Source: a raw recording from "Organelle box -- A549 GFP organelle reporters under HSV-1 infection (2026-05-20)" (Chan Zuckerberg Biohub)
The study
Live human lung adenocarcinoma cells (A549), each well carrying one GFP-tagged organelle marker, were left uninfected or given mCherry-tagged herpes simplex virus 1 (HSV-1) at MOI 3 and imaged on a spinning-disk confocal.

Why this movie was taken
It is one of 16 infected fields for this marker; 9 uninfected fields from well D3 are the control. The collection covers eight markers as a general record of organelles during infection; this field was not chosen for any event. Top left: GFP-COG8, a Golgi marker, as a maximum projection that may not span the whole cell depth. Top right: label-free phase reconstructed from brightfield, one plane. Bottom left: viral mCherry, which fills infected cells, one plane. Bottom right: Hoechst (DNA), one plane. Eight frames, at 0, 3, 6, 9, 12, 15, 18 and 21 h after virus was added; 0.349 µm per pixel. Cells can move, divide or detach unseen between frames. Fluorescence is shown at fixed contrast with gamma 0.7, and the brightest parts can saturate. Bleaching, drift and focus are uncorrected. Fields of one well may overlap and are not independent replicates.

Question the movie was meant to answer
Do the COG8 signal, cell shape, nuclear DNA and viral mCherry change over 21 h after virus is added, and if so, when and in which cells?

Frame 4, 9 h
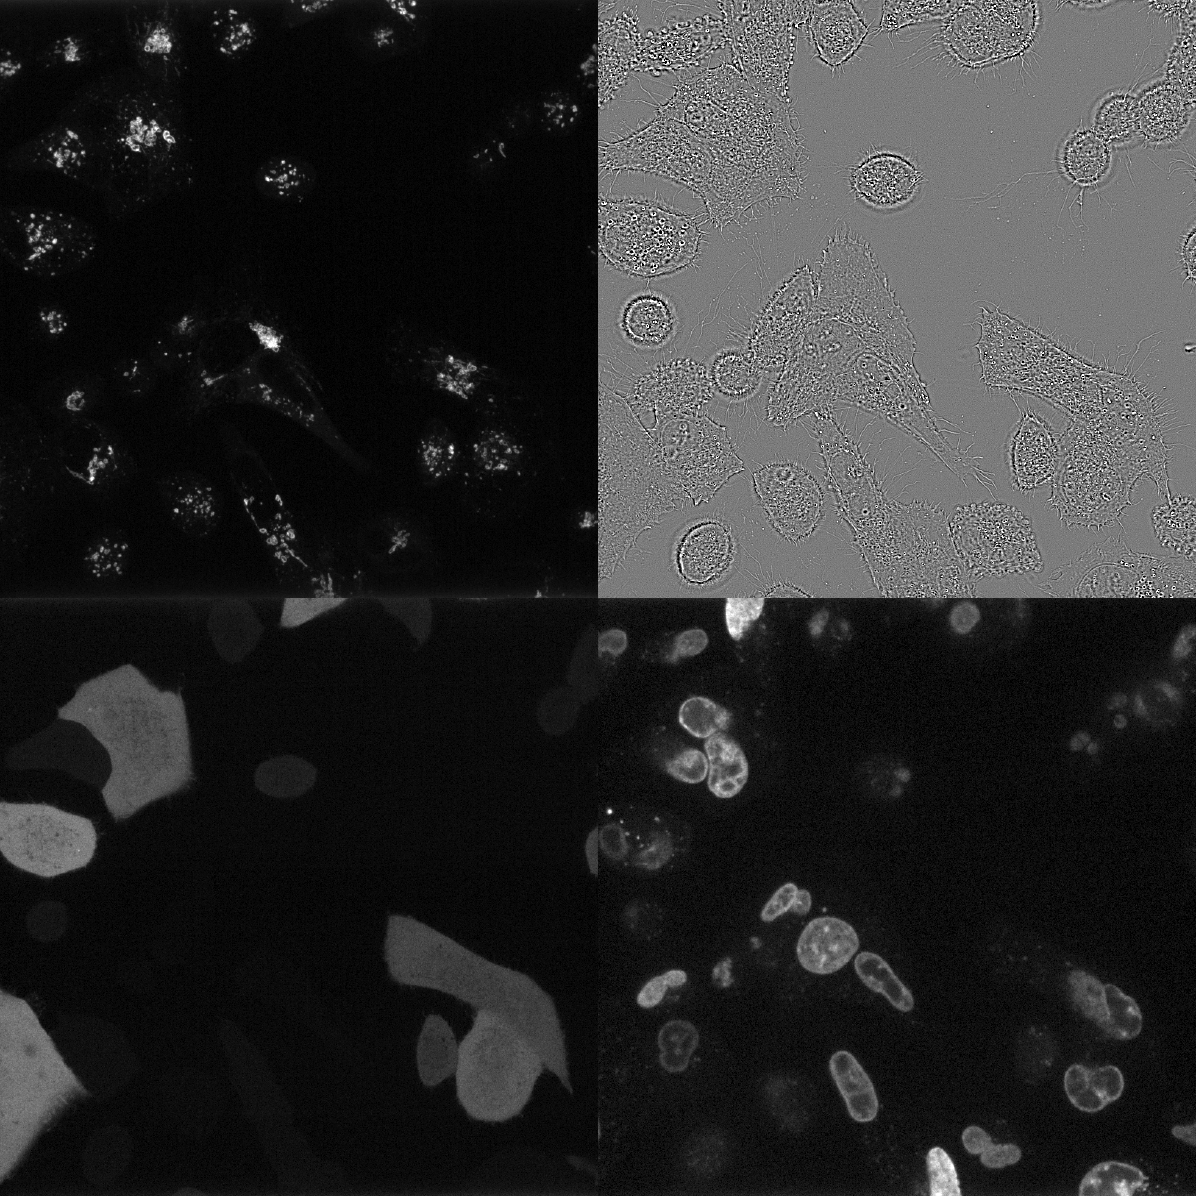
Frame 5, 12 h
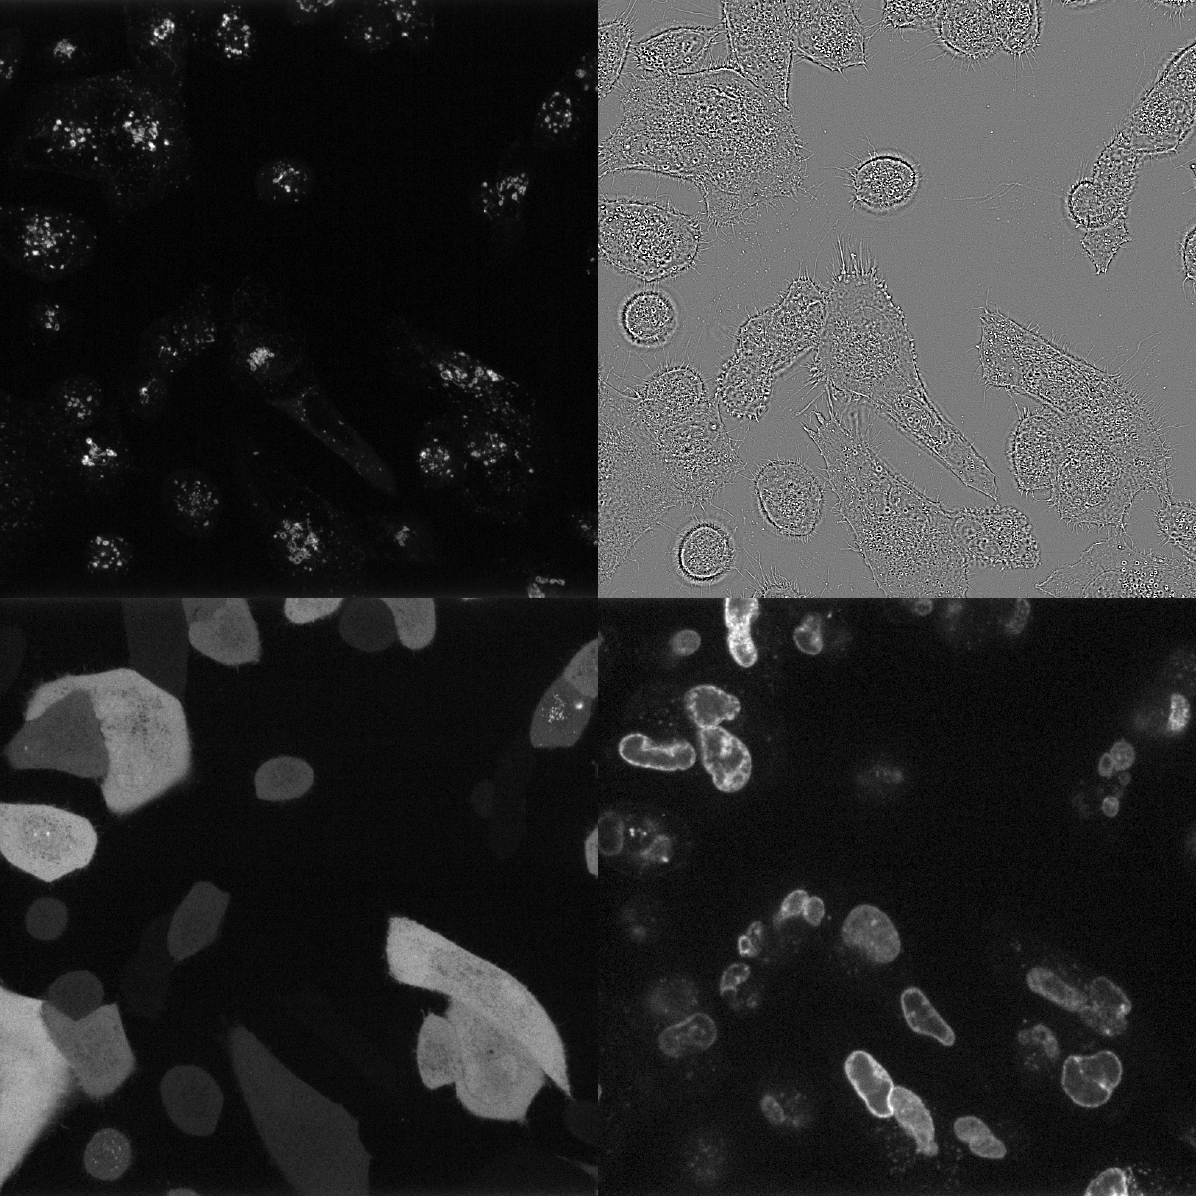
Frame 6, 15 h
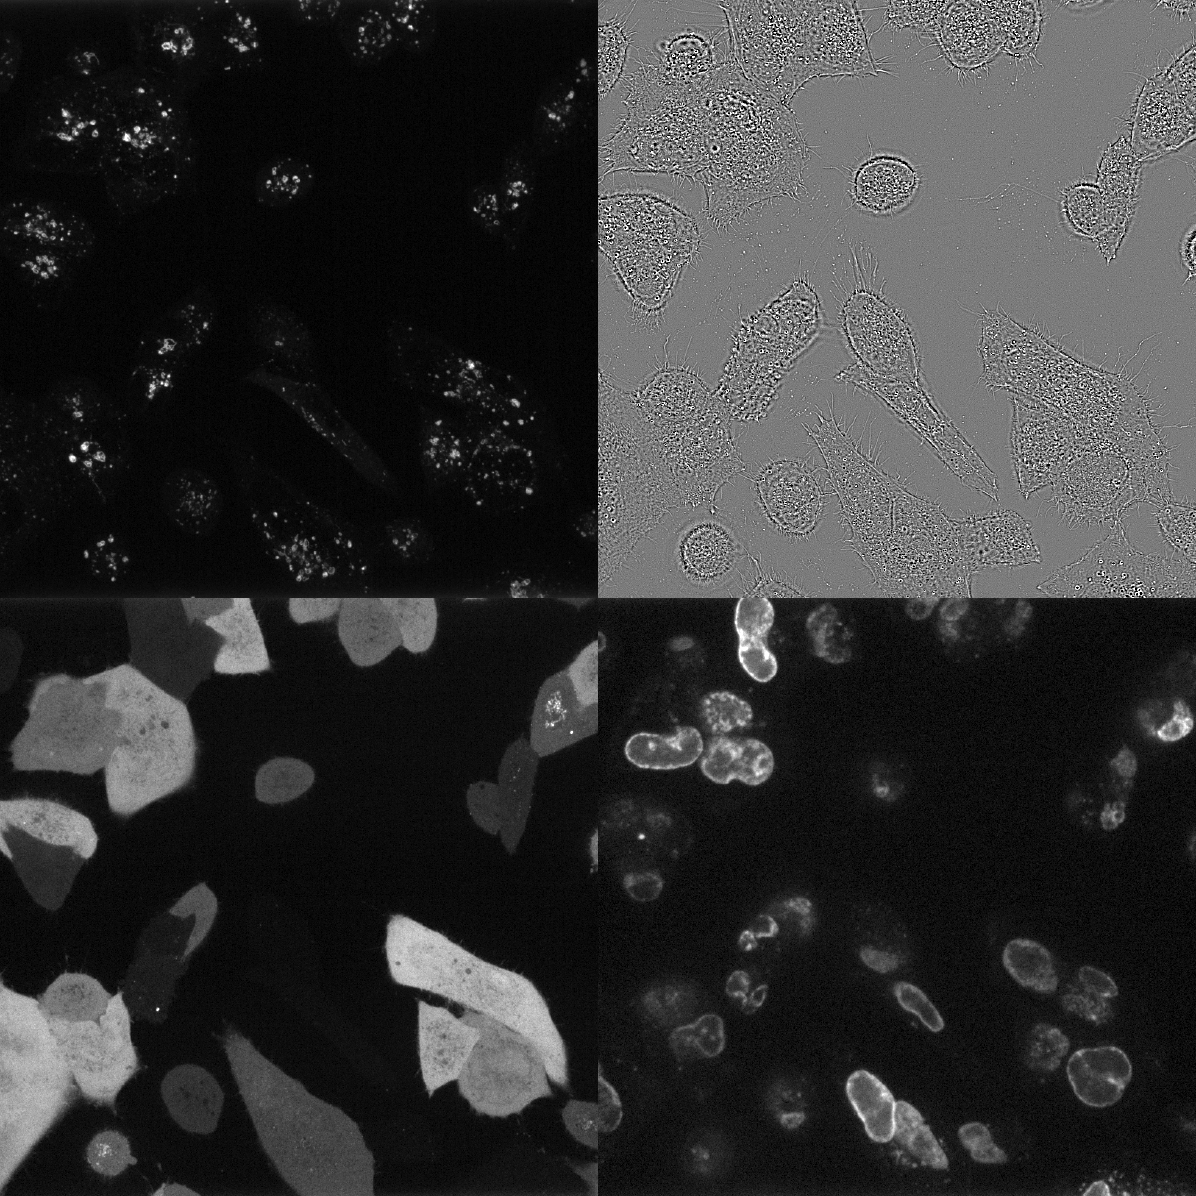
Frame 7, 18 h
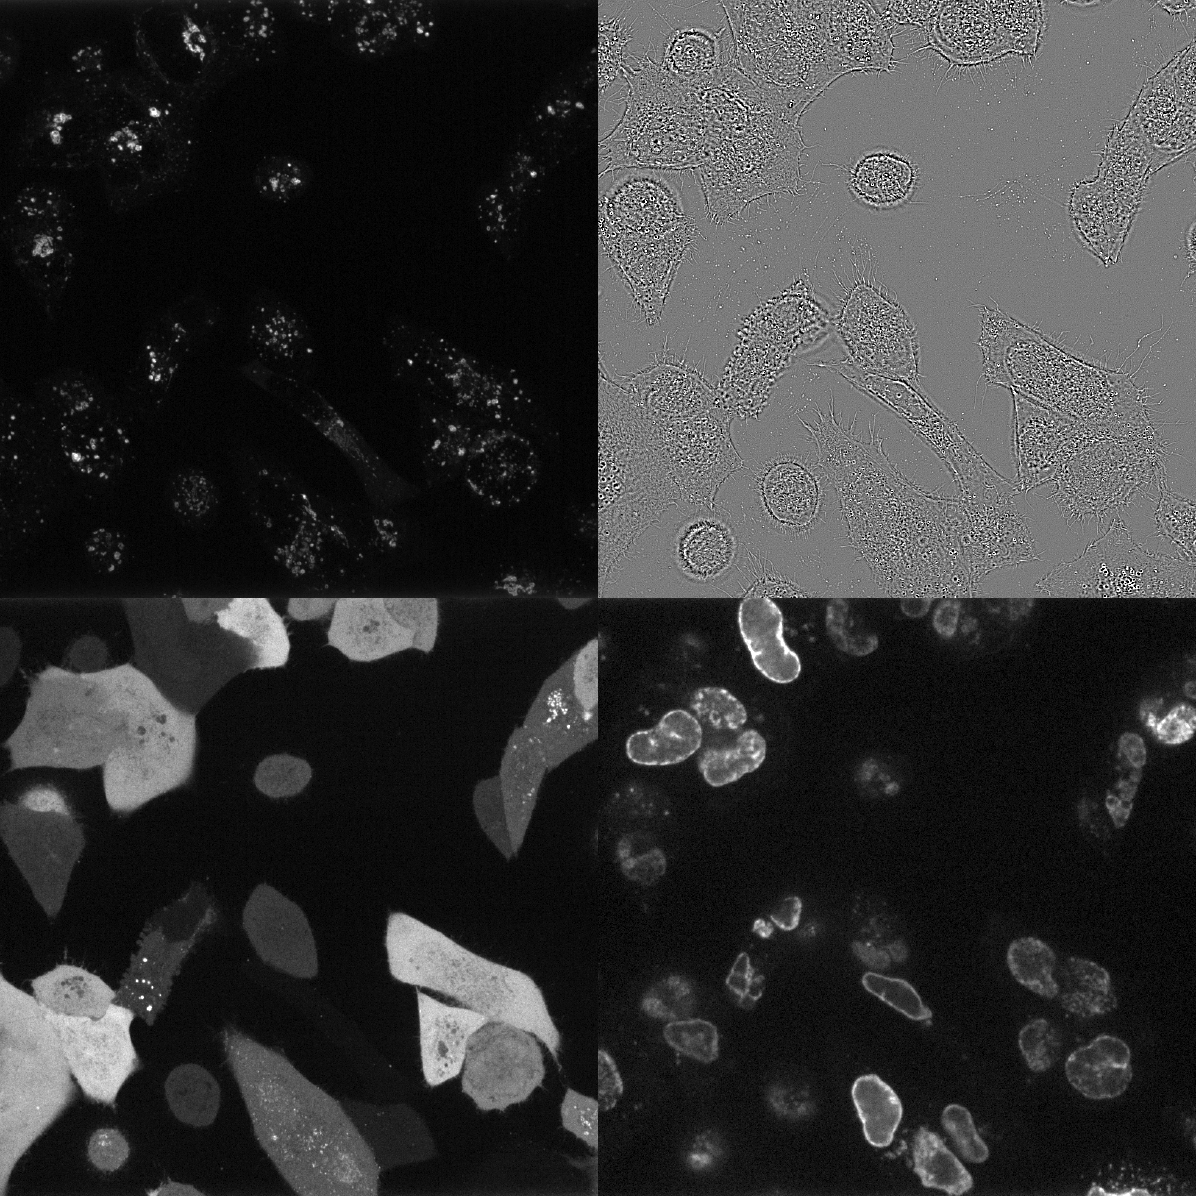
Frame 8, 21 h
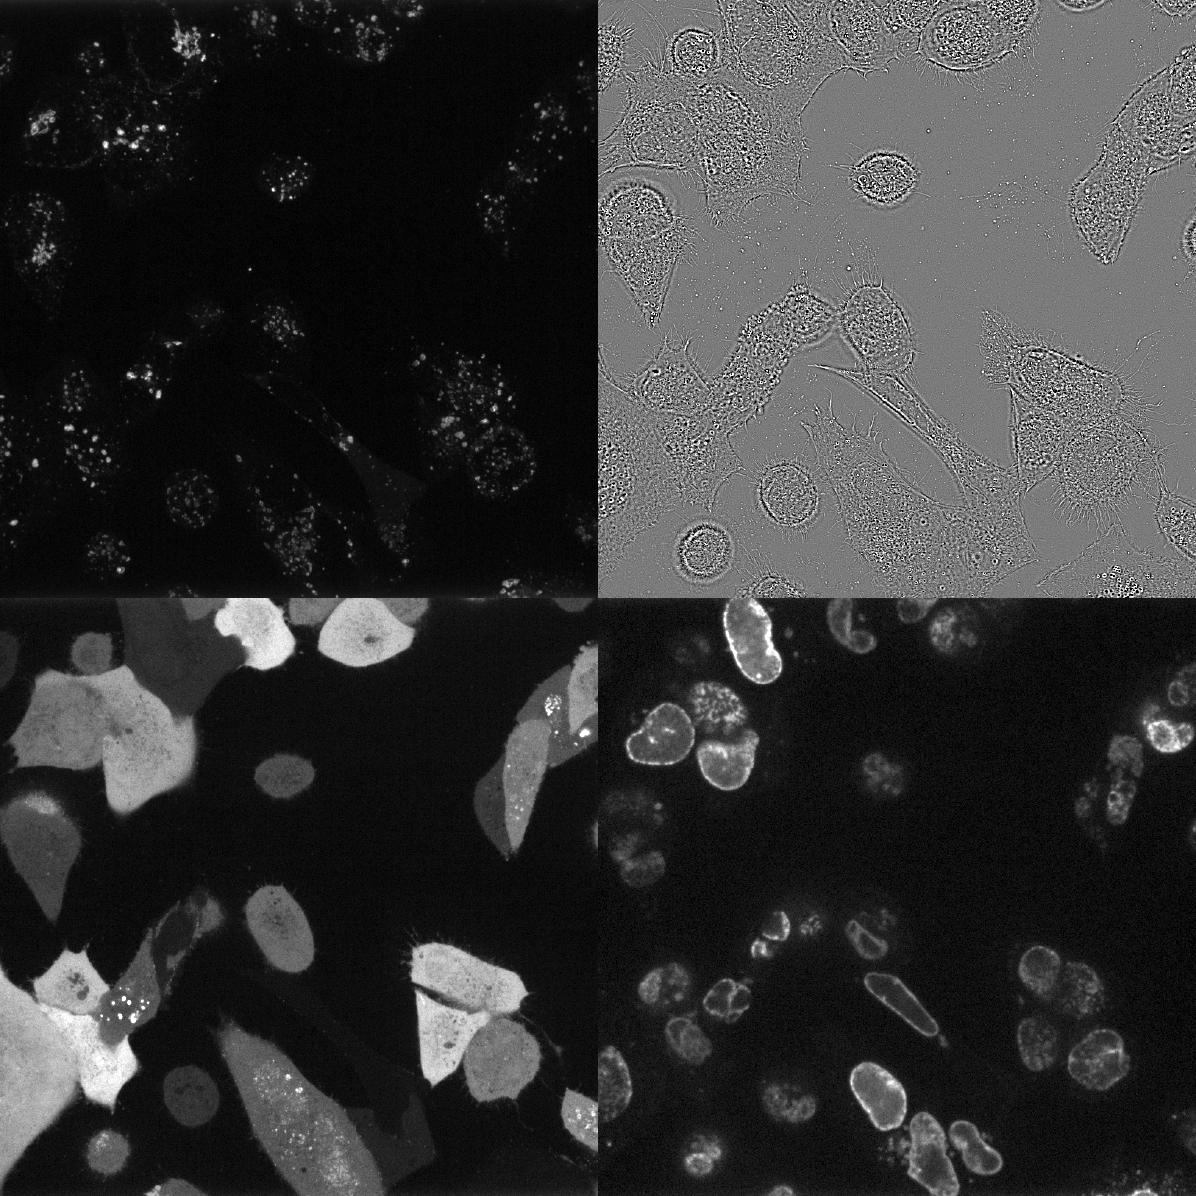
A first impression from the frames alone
Rim-bright nuclei in cells whose viral reporter stays low for at least 9 h. Frames: both cells keep Hoechst along the nuclear rim from 12 to 21 h while mCherry stays far below that of neighbours; the spindle cell stops rising. Established: HSV-1 replication compartments are known to push host chromatin outward. Inference: nuclear remodelling and reporter output are uncoupled, through stalled late expression, a defective or reporter-poor genome, or a stress effect on chromatin without full replication. Reporter level would then be a poor guide to infection stage. The low plateau, rather than delay, is what makes this unusual, because late starters elsewhere rise quickly.

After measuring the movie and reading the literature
Hollowed nucleus, yet almost no viral reporter
In one of the four infected fields examined, one herpes-exposed lung cell kept its DNA pushed to the edge of its nucleus for at least 12 hours, as strongly infected cells do, while its red viral reporter stayed about 20 to 30 times dimmer than typical from 12 hours on.

What is missing comes first. No stain shows viral DNA or protein in these cells, Hoechst and mCherry are single planes, and all infected fields are from one well. The cause is therefore untested, and one clear cell carries the claim.

HSV-1 replication is known to push host chromatin to the nuclear edge (PMC6832731). The first reader saw two cells with such rims but little viral reporter. One of the two holds.

The rim goes with infection. A rim-to-core Hoechst ratio above 1.6 occurred in 0 of 546 uninfected nucleus-frames and 122 of 350 infected-field ones from 12 h. The spindle cell is uniform at 6 h and ringed in 5 of 5 frames from 9 to 21 h, reaching 3.4, the top value at 21 h. A second segmentation found it in 3 of 5 frames and ranked it first in two and fifth in one. Its reporter is 21-34 times below the infected-field median from 12 to 21 h. It is not zero: the local step grows from 3.4 to 7.3 units, while GFP bleed-through predicts at most 0.5. An apparent larger bleed-through in a check came from glow at panel borders, far from this cell. Its compact COG8 patch is lost between 6 and 12 h, though bright spots partly return.

The raw excerpt could mislead in two ways. A single plane could miss signal above or below, but nucleus and process agree, and bright spindles exist elsewhere. COG8 is a projection, so its dispersal is seen without depth. Contrast scaling and saturation do not create the rim.

The upper cell is a slow riser: its reporter more than doubles after 12 h.

Three other infected fields gave 0 strict repeats. Three cells crossed both thresholds in single frames, and one of them kept a compact Golgi, so rim and Golgi change are not tightly locked. Plateaus at many heights are common, and of 31 automatic tracks with repeated rims, the spindle is the only one ending below 60. It is the bottom of a continuum. Low reporter at rim onset is also normal: several ringed nuclei climbed later.

The likeliest cause, inferred, is few, repressed or reporter-poor genomes. Stress without replication remains open. The nearest opened paper, PMC5161387, already links stable dim reporter to fewer replicating genomes. What remains new is one A549 cell with a complete rim and almost no reporter; I found none described in the passages read. Staining viral DNA and ICP8 in such cells would decide.

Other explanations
1. Ordinary delay (about 10%). For: low reporter at rim onset is common; the cell at (442,534) in field_C_3_3 goes 4 (9 h), 44 (12 h), 148 (21 h); the large main-field cell 11 (9 h) to 281 (21 h). Against: the spindle gains about 8 units in 12 h. This rival fits the upper cell well.

2. Reporter-deficient genome (about 20%, counted within the best explanation). For: strong rim, almost no reporter. Against: untested; at MOI 3 most cells should also get normal genomes (inference).

3. Stressed, leaky or dying cell without replication (about 15%). For: thin cell, low reporter. Against: attached with processes to 21 h, sharp faint outline, nucleus not shrinking overall (1925, 1916, 1443, 2055, 2386 px). The dip at 15 h speaks mildly for it. Not excluded.

4. Focus, cell thickness or neighbour glare (about 5%). Against: sharp rim in a single Hoechst plane, similar low mCherry in nucleus and process, bright spindle cells elsewhere, local step with flanks. No z-stack to close it.

5. GFP bleed-through (about 2%). Tested: mCherry/GFP slope in virus-free frames is 0.004-0.009 per unit, so the spindle's GFP haze of about 17-56 units predicts at most 0.5, versus 3.4-7.3 seen. A first pass seemed to show 3-6 units at similar haze; this vanished when a 30-pixel panel border, which glows in mCherry, was excluded.

6. Tracking error 9-12 h (about 5%). The nucleus moves about 19 µm between frames; identity is inferred. The 12-21 h part stands alone.

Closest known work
Nearest opened: PMC5161387. Same: reporter rank is kept through infection, and dim cells replicate fewer genomes (r about 0.5), so low, stable reporter with replication is expected. Differs: no chromatin measurement in the passages read; Vero and fibroblasts; MOI 10-100. What is left as new is one A549 cell with a full rim at roughly 3-5% of median reporter.

- PMC6832731 (opened). Same: live Hoechst shows chromatin moving outward as replication compartments grow. Differs: ICP4-positive cells; no near-reporter-null case in passages read.
- PMC6570482 (opened). Same: extreme variation and abortive low expressors. Differs: fibroblasts, ICP4 reporter, no rim link in passages read.
- PMC10374626 (opened). Same: low, intermediate and high expression classes; some A549 data. Differs: fixed cells; no rim mismatch in passages read.
- PMC7948757 (opened). Same: stages differ widely at MOI 3; Golgi fragments late. Differs: stages defined by viral reporters.
- PMC10901367 (opened). Same: variable reporter kinetics. Differs: no rim measure in passages read.
- PMC5378911, PMC5473834, PMC8673650 (abstracts only): marginalised chromatin in HSV-1.
- PMC5138200 (abstract only): few genomes initiate expression per cell.

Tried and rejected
- Low-reporter, rim-positive nuclei at 12-21 h: 7 nucleus-frames of 350. Four are the spindle; the other three are single frames of three cells.
- Field_C_3_3 round cell (372,258): net mCherry 5, 13, 12, 9, 7 at 9-21 h; dispersed COG8; folded nucleus; one frame above 1.6. Weak case.
- Field_C_3_13 cell at (369,459): net 6, 16, 19, 15, 35 with bright mCherry puncta, dispersed COG8, ringed by eye but above 1.6 only at 15 h. Weak case.
- Field_C_3_13 cell at (62,297): net 7, 10, 14 at 15-21 h, rc 1.65 at 21 h, yet COG8 still compact. Goes against a fixed link between rim and Golgi dispersal.
- Rim versus mCherry correlation: 0.43 (9 h), 0.35 (12 h), then -0.12 to -0.02 (15-21 h), three infected fields. Defocused nuclei dilute it; weak support only.
- Converse case: a late cell reached mCherry 100 (18 h) and 247 (21 h) with rc 1.0 at 12 h and 1.89 at 21 h. It does not precede its reporter with a rim as the spindle does.
- Field_C_3_7 patch at (185,250): background patch fell on a bright cell, negative values; discarded.
- Alternative metric: control maximum is 1.33, so 0 of 381 controls above it is by construction; only 23 of 145 infected nuclei at 12-21 h exceed it.

